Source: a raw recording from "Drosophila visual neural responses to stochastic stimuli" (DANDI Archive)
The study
The authors altered ion channel expression in single cell types of the fly motion-detection circuit, to ask how the timing of excitatory and inhibitory inputs relates to the speed tuning of direction-selective T4 (light edge) and T5 (dark edge) neurons. T4 receives excitation from Mi1 and Tm3 and inhibition from Mi4 and CT1.

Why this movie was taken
It is one of many recordings, from manipulated and control flies, not chosen for what it shows. This living female carries RNAi against the potassium channel slowpoke in Tm3; the imaged cells are T4 and T5 in the optic lobe, with GCaMP6f (brighter when calcium rises), under two-photon. Left: fluorescence, fixed contrast. Right: dF/F against each pixel's 25th percentile in this clip, -47.4% (black) to +525.7% (white), dim pixels damped. The clip covers 0 to 59.69 s, the first 780 of 12762 raw frames, 4 averaged per frame (about 0.31 s, taking the stated 13 Hz as correct), 1 px smoothing. Visual stimuli were used in the session, but what was shown and when is not stored. Frames appear already motion-corrected (black margins, jumps possible); bleaching is uncorrected. Stripes or uniform flicker are probably stray stimulus light. No scale; the view may be rotated or mirrored.

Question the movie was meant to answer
Does calcium in T4 and T5 neurons change during the clip, and if so where, when and for how long?

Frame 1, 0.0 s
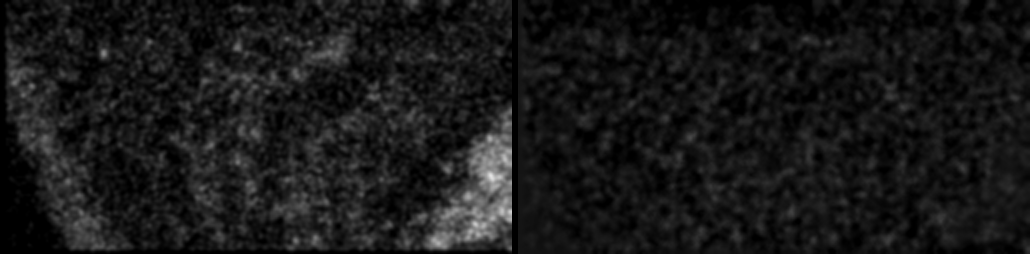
T4 and T5 neurons, the first strongly direction-selective cells in the fly's motion pathway, are close to rest here. In *Drosophila*, T4 dendrites in the medulla's innermost layer (M10) compare inputs from neighbouring points in visual space: fast excitation from Mi1 and Tm3, and inhibition from Mi4 and CT1. T5 does a similar computation for dark edges in the lobula. Both send axons to the lobula plate, where four layers each represent one direction of motion [PMC5582866]. When a preferred edge passes, the cell depolarizes, voltage-gated channels let calcium in, and GCaMP6f brightens.

Slowpoke is a calcium-activated potassium channel that helps repolarize the membrane. Knocking it down in Tm3 probably changes the timing of one excitatory input to T4; T5, which Tm3 does not drive directly, should be less affected.

Resting GCaMP6f outlines a broad, dim neuropil, probably lobula plate with T4/T5 terminals. A brighter band at the tissue edge, set apart by a gap crossed by thin fibres, fits the M10 dendrites with the chiasm between. The brightest patch, on the other side, is made of rounded, touching profiles, as expected of T4/T5 cell bodies, which lie in the lobula plate cortex [PMC6797552]. Brighter resting signal may mean more indicator rather than more calcium. The dF/F map shows only fine, noise-like speckle, with no coherent active terminal or layer.

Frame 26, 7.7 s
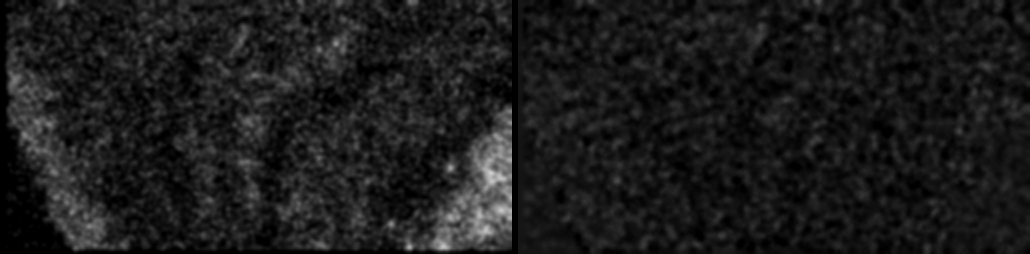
T4 and T5 stay near rest for almost all of these first 7.7 s. No terminal field rises in dF/F, and the faint speckle rearranges from frame to frame, as photon noise would. The few bright points are pixel-sized, last a single frame and include one at the tissue edge, so they are probably detector noise rather than calcium entering a terminal.

The patch of probable cell bodies holds its intensity, which favours high indicator content over a response in progress, though steady raised calcium would look the same. The outer band, probably T4 dendrites, is also steady until about 7.4 s, but by 7.7 s it is roughly 20% brighter, a first hint that its inputs are being driven. Faint strands persist within the dim neuropil, so they are probably real bundles of processes or layers.

T4 and T5 are known to be fairly quiet without preferred motion, so the simplest guess is that no effective stimulus has yet reached these terminals. Losing slowpoke in Tm3 is not causing obvious ongoing T4 activity here, but weak or very brief events could be missed.

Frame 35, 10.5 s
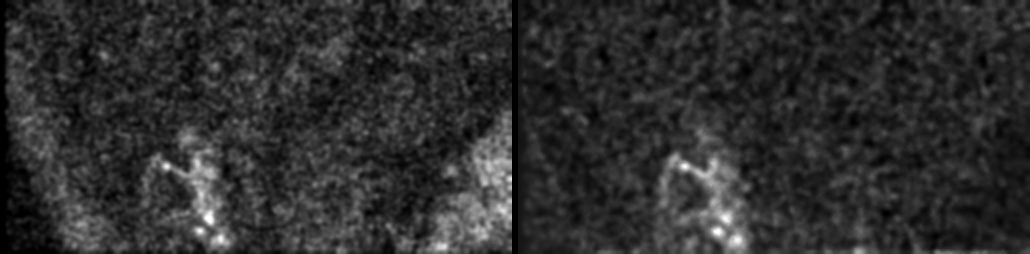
A small group of T4 or T5 processes has just fired a strong, local calcium response, after a weaker and broader rise in the outer band. The band climbs to about 40% above rest near 8.0 s and sinks back to 10 to 20% by about 10 s, while no terminals respond. It begins about when stray light starts to climb, so the band's processes, probably T4 dendrites, may be sensing the start of a brightening stimulus that is still too weak, or not yet in the right place, to make terminals fire.

At 10.2 s a few processes near the neuropil edge rise faintly; by 10.5 s GCaMP6f picks out a thin bent neurite joined to a column of bright swellings, with a fainter haze around them. The beaded shape suggests axon terminals, where voltage-gated channels would admit calcium to drive transmitter release, probably from one or a few cells.

The rest of the neuropil shows no matching rise. Light outside the tissue has about doubled since 7.7 s, so a bright edge may be entering a few receptive fields. That would favour T4, though spontaneous firing is still possible. A small tissue shift at 10.5 s would less easily explain such strong, confined brightening.

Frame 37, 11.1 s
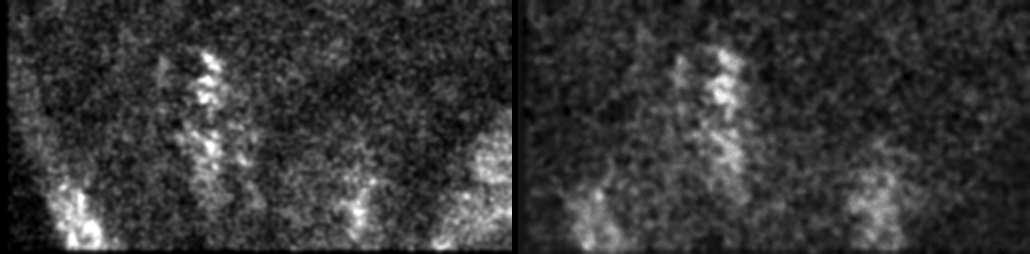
Calcium activity is now travelling through the T4/T5 array. The terminals that fired first fade as their neighbours farther along the same narrow strip switch on. GCaMP6f is brightest in a cluster of swellings at 10.8 s, then by 11.1 s the strongest swellings lie beyond them, leaving a weaker, diffuse trail. Because these cells map visual space in order, an edge sweeping across neighbouring receptive fields would probably produce this sequence. That makes isolated spontaneous firing less likely, and "one or a few cells" now looks too few.

Two further groups joined at 10.8 s. One is in the outer band, which roughly triples in brightness at its active end by 11.1 s and spreads along it, as expected if dendrites there share the retinotopic drive. The other lies across the neuropil, nearer the bright patch, and is already weakening at its core, possibly terminals in another lobula plate layer. The bright patch shows little dF/F change, which argues against a general focal shift. Light outside the tissue keeps rising through the wave, so a bright edge is probably crossing the screen and T4 is the likelier source, although the indicator itself does not separate T4 from T5.

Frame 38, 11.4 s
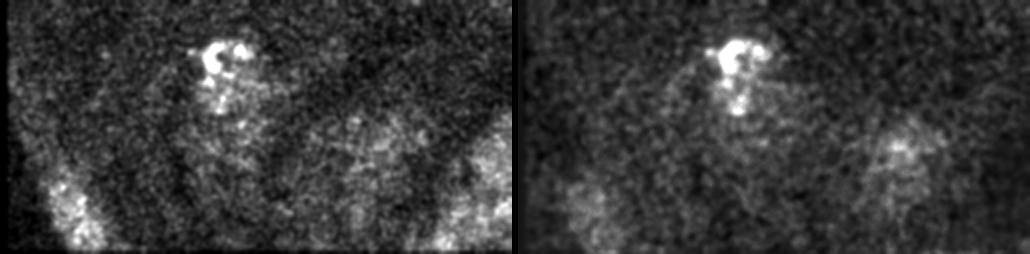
The wave of T4/T5 activity has moved another step along the strip, and the terminals at its leading end now give their strongest response so far. GCaMP6f fills a hooked cluster of swellings there, probably the terminal arbor of one or a few cells, while most of the swellings behind it have dropped to a faint haze within 0.3 s. Such a quick fall is near the limit of GCaMP6f's own decay, so drive to those cells was probably brief.

The group across the neuropil has advanced in the same direction, its active zone shifting while its former core fades. The weakening I noted there was therefore probably the wave moving on, not the response ending. Two separate fields advancing together fit one edge crossing aligned retinotopic maps better than calcium spreading inside a single neuron. The outer band is only just past its peak, still nearly three times its resting brightness at its active end, so the probable T4 dendrites stay driven while the terminals' activity shifts. The bright patch still shows little dF/F change.

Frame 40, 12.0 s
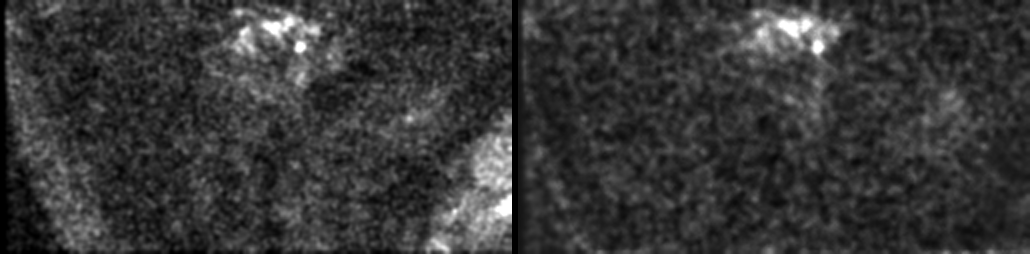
The T4/T5 wave has reached the edge of the imaged neuropil, so later darkening here may mean it has left the view, not that the drive has stopped. GCaMP6f lights a compact knot of swellings beyond the earlier hook at 11.7 s. By 12.0 s the strongest swellings lie farther on and spread sideways, with only haze left where the hook was. Each set of terminals stays bright for roughly 0.3 to 0.6 s, as expected if an edge crosses small receptive fields and voltage-gated calcium entry is brief.

The group across the neuropil keeps advancing the same way but weakens to a faint patch, so fewer cells there are probably driven, or their terminals lie outside this plane. The outer band has returned close to baseline. The bright patch holds its place with little dF/F change, so tissue drift is unlikely to explain the moving activity. Any slowpoke effect on Tm3 timing cannot be read from one unaligned pass without a control.

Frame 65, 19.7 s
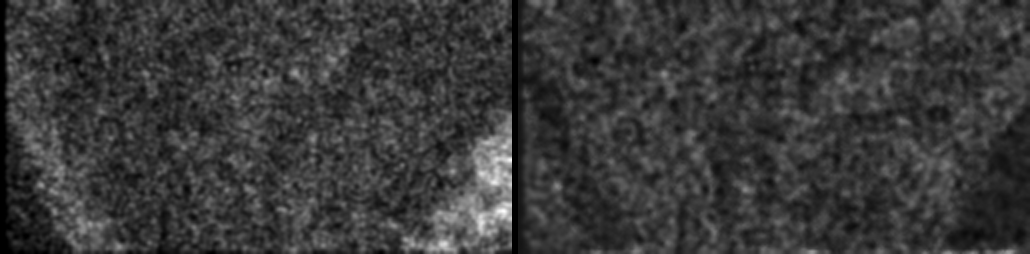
T4 and T5 have returned to rest, and the calcium wave leaves no lasting activity behind it. The terminals at the neuropil edge, still strongly lit at 12.0 s, pass the signal to the very border of the view by 12.6 s and are indistinguishable from their surroundings by 12.9 s; the weaker group across the neuropil is quiet too. The visible response therefore lasted about 2.5 s in total, though each set of terminals was active for only about half a second. This clearance fits calcium channels closing as the cells repolarize, with pumps and buffering removing calcium and GCaMP6f then dimming. The wave may have continued outside the view.

No terminal group responds from then to 19.7 s. Light outside the tissue keeps climbing until about 14 s and then holds level, so the bright edge has probably finished crossing and left a steady bright scene. T4 needs moving brightness increments, so its silence under steady light is expected. Slowpoke loss in Tm3 produces no obvious prolonged T4 firing here.

The faint, broad lift in dF/F at 19.7 s is shared by the area outside the tissue, so it is stray light rather than a diffuse calcium rise.

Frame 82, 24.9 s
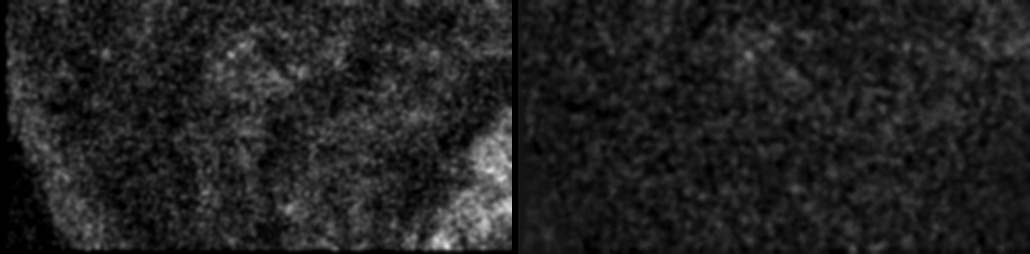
A second wave of calcium activity has crossed the T4/T5 array and almost died away, after the cells stayed at rest until about 21.8 s. By 22.2 s GCaMP6f lights a pair of thin, straight neurites just inside the outer band, probably axons or fibres in the chiasm. By 23.1 s a branched, beaded arbor is strongly active deeper in the neuropil, together with a separate cluster near the bright patch. By 23.7 s activity has passed to terminals farther along, and by 24.0 s it is a weaker, diffuse zone. Only a faint trace remains at 24.9 s.

Two fields again shift together, along much the same two strips and in the same direction as in the first wave, so another edge crossing aligned retinotopic maps is likelier than independent spontaneous firing. This time light outside the tissue is falling, from about 21 to 26 s, and the outer band stays silent. A dark edge following the bright one would do this: T5 would fire and T4 would not, which fits the band being T4 dendrites. The roughly 2 to 3 s sequence again gives no sign of prolonged firing.

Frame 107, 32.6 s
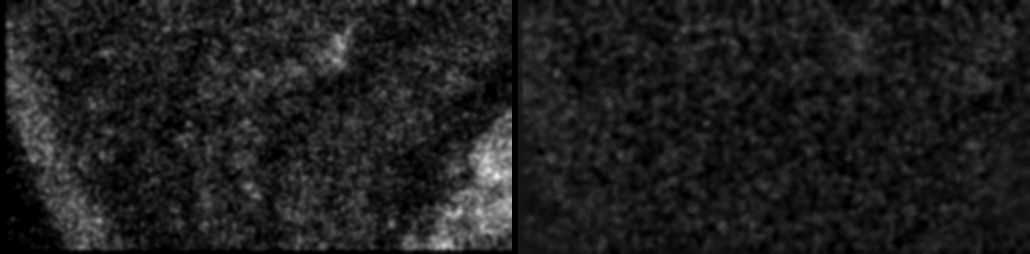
T4 and T5 return to rest after the second wave, and a weak new response starts at the end of the interval. The last trace of the wave is gone by about 25.5 s, light outside the tissue is back to its dark level from 26 s, and no terminal group rises above the speckle through 31.4 s. As after the first wave, slowpoke loss in Tm3 leaves no obvious lingering calcium.

From 31.7 s the outer band brightens along much of its length, reaching about 30% above rest by 32.0 to 32.3 s, just as stray light begins to climb again. The same thing happened about 2 s before the first wave and not before the second, so the probable T4 dendrites may respond to the start of each brightening.

At 32.6 s GCaMP6f also picks out a small swelling with a short, thin neurite in the neuropil, where only a faint strand was seen before. This could be calcium entering one or a few axon terminals. However, dF/F shows only a faint haze there, far weaker than in the earlier waves, so a small focal shift bringing a process into the plane remains possible.

The timing, roughly 10 s after the second wave began, resembles the earlier spacing and may mean that a stimulus is repeating.

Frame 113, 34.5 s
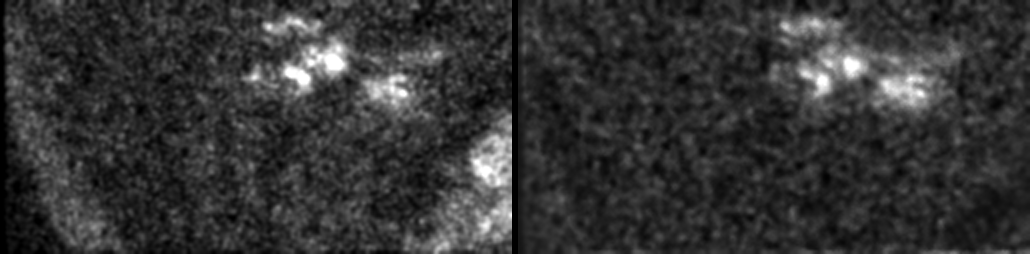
A third wave of calcium activity is now crossing the T4/T5 array, after a weak response that died away. The small swelling from 32.6 s peaks near 32.9 s and returns close to baseline by 33.5 s. Its strong firing at 34.2 s makes brief, weak drive likelier than a focal shift.

The wave begins at 33.8 s in processes near the neuropil edge on the bright patch's side. By 34.2 s GCaMP6f fills a branched neurite there and the separate swelling; by 34.5 s both fields have recruited terminals closer to the outer band, while the branch fades. This is toward the end of the array where the first two waves finished, so an edge may now be entering from the opposite side.

All three waves begin about 12 s apart, strengthening the case for a repeating visual stimulus over spontaneous firing. Light outside the tissue is rising again, as in the first wave, which favours a bright edge and T4. The outer band's weak rise, which began near 31.7 s, has sunk back to baseline, and the band does not yet share the terminals' strong response.

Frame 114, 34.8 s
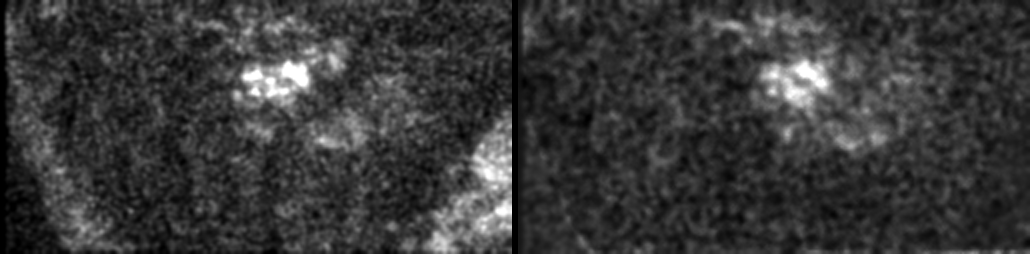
The third T4/T5 wave has advanced another step toward the outer band, with drive now concentrated in one compact group of terminals. GCaMP6f marks a cluster of merged swellings beside the pair that was brightest at 34.5 s. The rear swelling of that pair has dropped to haze within 0.3 s. The cluster overlaps the front swelling, so some terminals may still be active while neighbours join them. This handover fits brief calcium entry in cells with adjoining receptive fields.

The field nearer the bright patch shifts in a similar direction but weakens into a diffuse patch, as its counterpart did in the first wave. Activity near the neuropil edge also fades to a thin trace. If these fields are different lobula plate layers, their unequal strength could mean that the motion matches one layer's preferred direction better, though out-of-plane terminals would look similar. The bright patch itself is up by about a quarter in one part, a small signal that may come from the cell bodies of active neurons. The outer band is only starting to rise at one end, and slowpoke's effect remains unreadable without a control.

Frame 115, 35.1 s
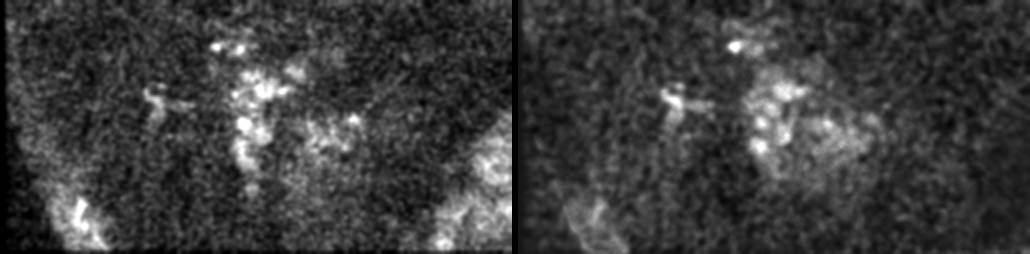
The third T4/T5 wave has broadened from one compact group into a row of active terminals extending across the neuropil. The brightest swellings at 34.8 s have fallen to haze, while calcium remains high where the old and new groups overlap. GCaMP6f now fills several separate swellings beyond them, and a short branched neurite, probably one axon arbor, lights up closer to the outer band. A small pair near the neuropil edge also joins in. Such near-simultaneous recruitment could mean that an extended edge is crossing many receptive fields at once, or that terminals in neighbouring layers share the drive.

The field nearer the bright patch no longer simply weakens: it spreads into a wider, diffuse zone with one stronger swelling.

The outer band now responds strongly at one end, more than doubling its resting brightness within 0.3 s. It is the same stretch that responded in the first wave, although this wave runs the other way. Dendrites of all four T4 subtypes share the same layer, so a bright edge moving in either direction would be expected to raise calcium there, while the terminals that respond depend on direction.

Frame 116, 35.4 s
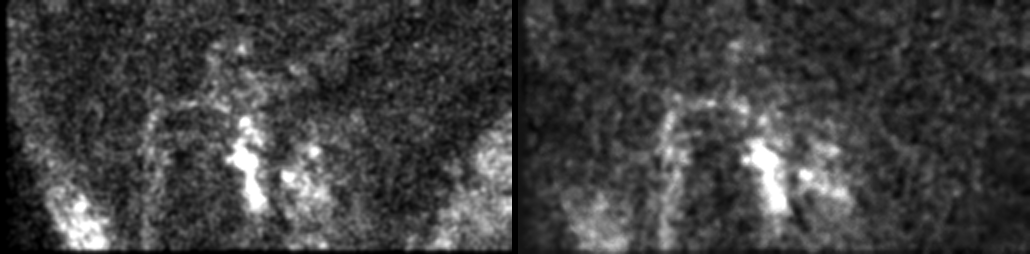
The third T4/T5 wave has concentrated into its strongest response, and calcium is now also raised in the fine processes that probably feed these terminals. Most swellings at the rear of the row fade to haze within 0.3 s, while those at its leading end merge into a dense column near the top of the dF/F scale. Several neighbouring cells probably fire together there, their GCaMP6f signals blending. The field nearer the bright patch advances the same way, into a few discrete swellings.

A long, thin process now arches from near the column toward the outer band, then turns and runs beside it. It is probably one or more axons, with calcium entering as they depolarize. The branched neurite I called an axon arbor lies near its bend, so it may have been part of this path.

The outer band's dF/F rise now fills its interior, favouring dendritic calcium over tissue movement.

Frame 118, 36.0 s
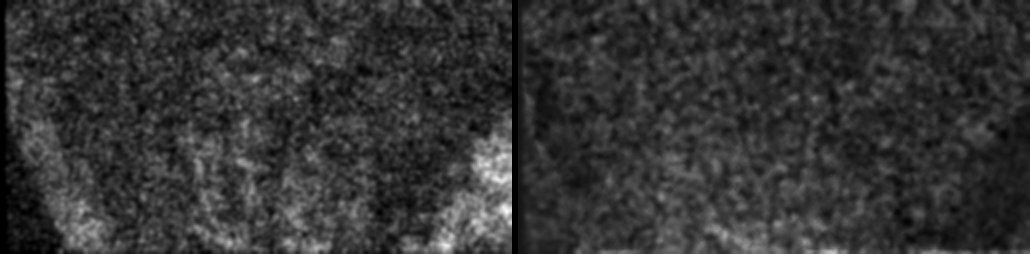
The third T4/T5 wave passes through its last visible terminals and leaves the imaged field, and the cells behind it return close to rest. By 35.7 s the dense column has collapsed to two small swellings, while GCaMP6f lights terminals at the border of the view in both fields. By 36.0 s these too are reduced to a thin trace. Darkening here probably means the edge has moved on, not that the drive has stopped.

The wave ends where the first two began, so it ran through the array in the opposite direction. It also used different strips of terminals: its two fields lie between the two that the first and second waves used. Four parallel strips answering in pairs to opposite motion fit the four lobula plate layers, each holding one preferred direction [PMC5582866]. Two layers answering at once would suit an oblique edge.

The column's fall within about 0.3 s is very fast for GCaMP6f, so calcium entry there was probably brief, although a small focal shift could exaggerate it. The straight process beside the outer band outlasts the column slightly, then fades by 36.0 s; the band's own rise also subsides, as expected if its dendrites lose their drive.

The visible wave lasted about 2 s, with no obvious prolonged activity despite slowpoke loss in Tm3.

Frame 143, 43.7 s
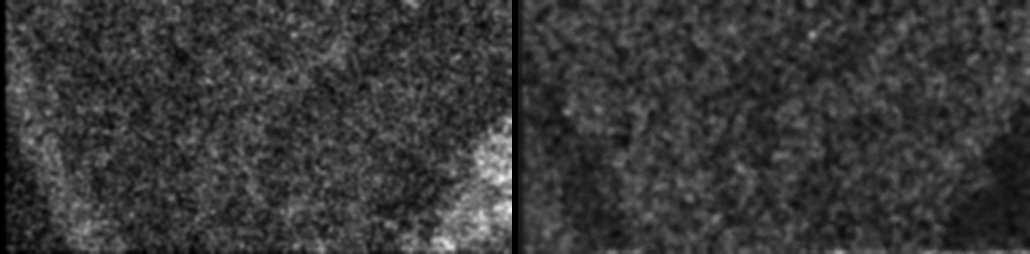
T4 and T5 are back at rest through this interval, so the third wave, like the first two, leaves no lasting calcium signal in view. The thin trace at the neuropil edge is gone by 37.2 s. The faint strands still visible at 36.0 s sink into the background, partly because stray light keeps climbing until about 38 s, and perhaps as the last raised calcium is cleared. No terminal group or dendritic band rises above the speckle through 43.7 s.

Light outside the tissue then holds level to the end of the interval, as it did after the first wave. If a bright edge has filled the screen and stopped, T4 has no moving increment to report, and T5 must wait for a darkening.

At 43.7 s a small, faint dF/F patch appears just inside the outer band. It barely exceeds the noise and follows a brief tissue shift at 43.4 s, so movement explains it better than calcium entry.

If the roughly 12 s spacing holds, a fourth wave should begin near 45 to 46 s; its absence would weaken the case for a regularly repeating stimulus. The quiet gap again shows no obvious ongoing firing despite slowpoke loss in Tm3.

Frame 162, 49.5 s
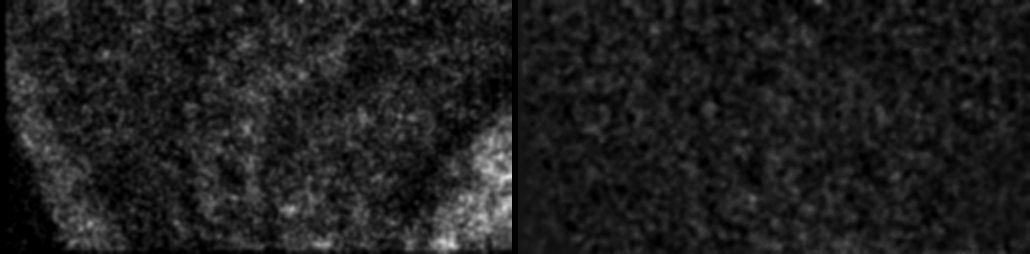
A fourth wave of calcium activity crosses the T4/T5 array within this interval. The terminals are at rest until about 45.8 s. At 46.2 s GCaMP6f fills swellings near the neuropil edge on the bright patch's side, and by 46.8 s a beaded row nearer the outer band, with a weaker, diffuse group behind. By 47.7 s these are quiet, and terminals far across the neuropil fire strongly, joined by a smaller group and a thin neurite, probably axonal, inside the outer band. The wave thus runs the same way as the third, over much the same strips, and against the first two.

Most terminals have faded by 48.3 s, but one swelling brightens again at 48.9 s and stays weakly raised at 49.5 s. It shows that single sites can linger after the edge has passed, though one site cannot be tied to slowpoke.

The onset keeps the roughly 12 s spacing and strengthens the case for a repeating stimulus. Light outside the tissue falls from about 44 to 50 s, as it did around the second wave, and the outer band again does not respond. A dark edge driving T5 explains both, with the band holding T4 dendrites.

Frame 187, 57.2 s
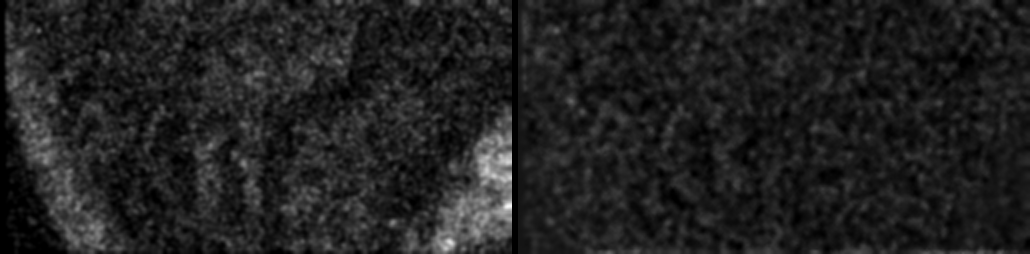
T4 and T5 terminals stay at rest through almost all of this interval. The one swelling that lingered after the fourth wave fades out by 50.5 s, and no other terminal group rises above the speckle from then to 57.2 s. Loss of slowpoke in Tm3 again produces no obvious ongoing firing during the gap.

The outer band does respond. It is flat until 55.4 s, jumps to about 35% above rest at 56.0 s, and then declines slowly, still about 20% up at 57.2 s. This is the third time the band has brightened before any terminals: it did so at about 8 and 32 s, each time as stray light began to climb, and never before the waves that came with falling light. The bright patch does not brighten with it, and a small sideways shift of the tissue would not keep returning at the same phase. Weak dendritic calcium in T4 at the start of a brightening is therefore likelier than movement, although it does not yet make the terminals fire.

Four waves spaced about 12 s apart predict a fifth near 57.5 to 59 s, so the terminals' silence still fits a repeating stimulus.

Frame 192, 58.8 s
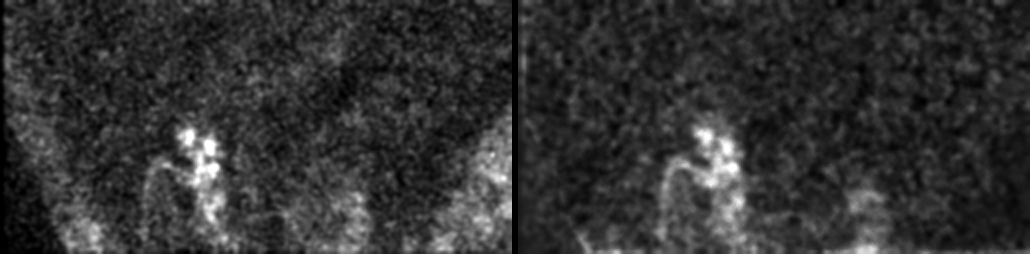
A fifth wave of calcium activity has started in the T4/T5 array, inside the window the 12 s spacing predicted. The terminals rest through 58.2 s; at 58.5 s GCaMP6f rises weakly in a few processes near the neuropil edge, and by 58.8 s a column of swellings farther in fires strongly. These are probably axon terminals with calcium channels open. A thin process, probably an axon, arches from the column toward the outer band and also carries raised calcium.

This bent neurite and column resemble the response at 10.5 to 10.8 s, four cycles earlier, so the same cells are probably driven again by a similar edge. That favours a repeating stimulus over spontaneous firing.

A weaker, diffuse group nearer the bright patch joins, as does one end of the outer band, by about half its resting brightness, probably in dendrites. The bright patch dims slightly with a small tissue shift, which would not explain such confined rises. Light outside the tissue has doubled since 56 s, as it had when the first wave began, so a bright edge and T4 are the likelier reading; slowpoke's effect remains unreadable without a control.

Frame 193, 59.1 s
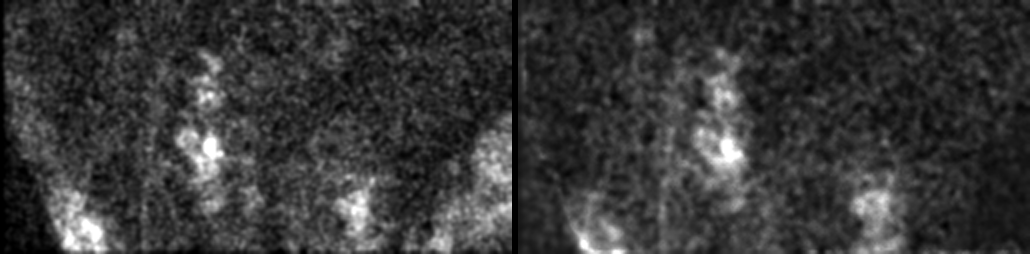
The fifth T4/T5 wave is advancing along the strip, away from the neuropil edge where it began. The rear swellings of the column fade within 0.3 s, one near the middle stays strongly active, and GCaMP6f picks out two weaker swellings farther ahead. This overlap fits brief calcium entry in cells with adjoining receptive fields.

The arching process loses most of its signal, leaving a faint, straight strand beside the outer band. It is probably an axon that depolarized briefly and is now clearing calcium.

The diffuse group nearer the bright patch condenses into stronger swellings, and the outer band responds clearly over a larger stretch, probably in dendrites sharing the drive. The bright patch shows little dF/F rise, so the small focal shift I raised at 58.8 s explains little of this. The first wave also recruited both regions as it advanced, which strengthens the case for a repeating edge driving many of the same cells.

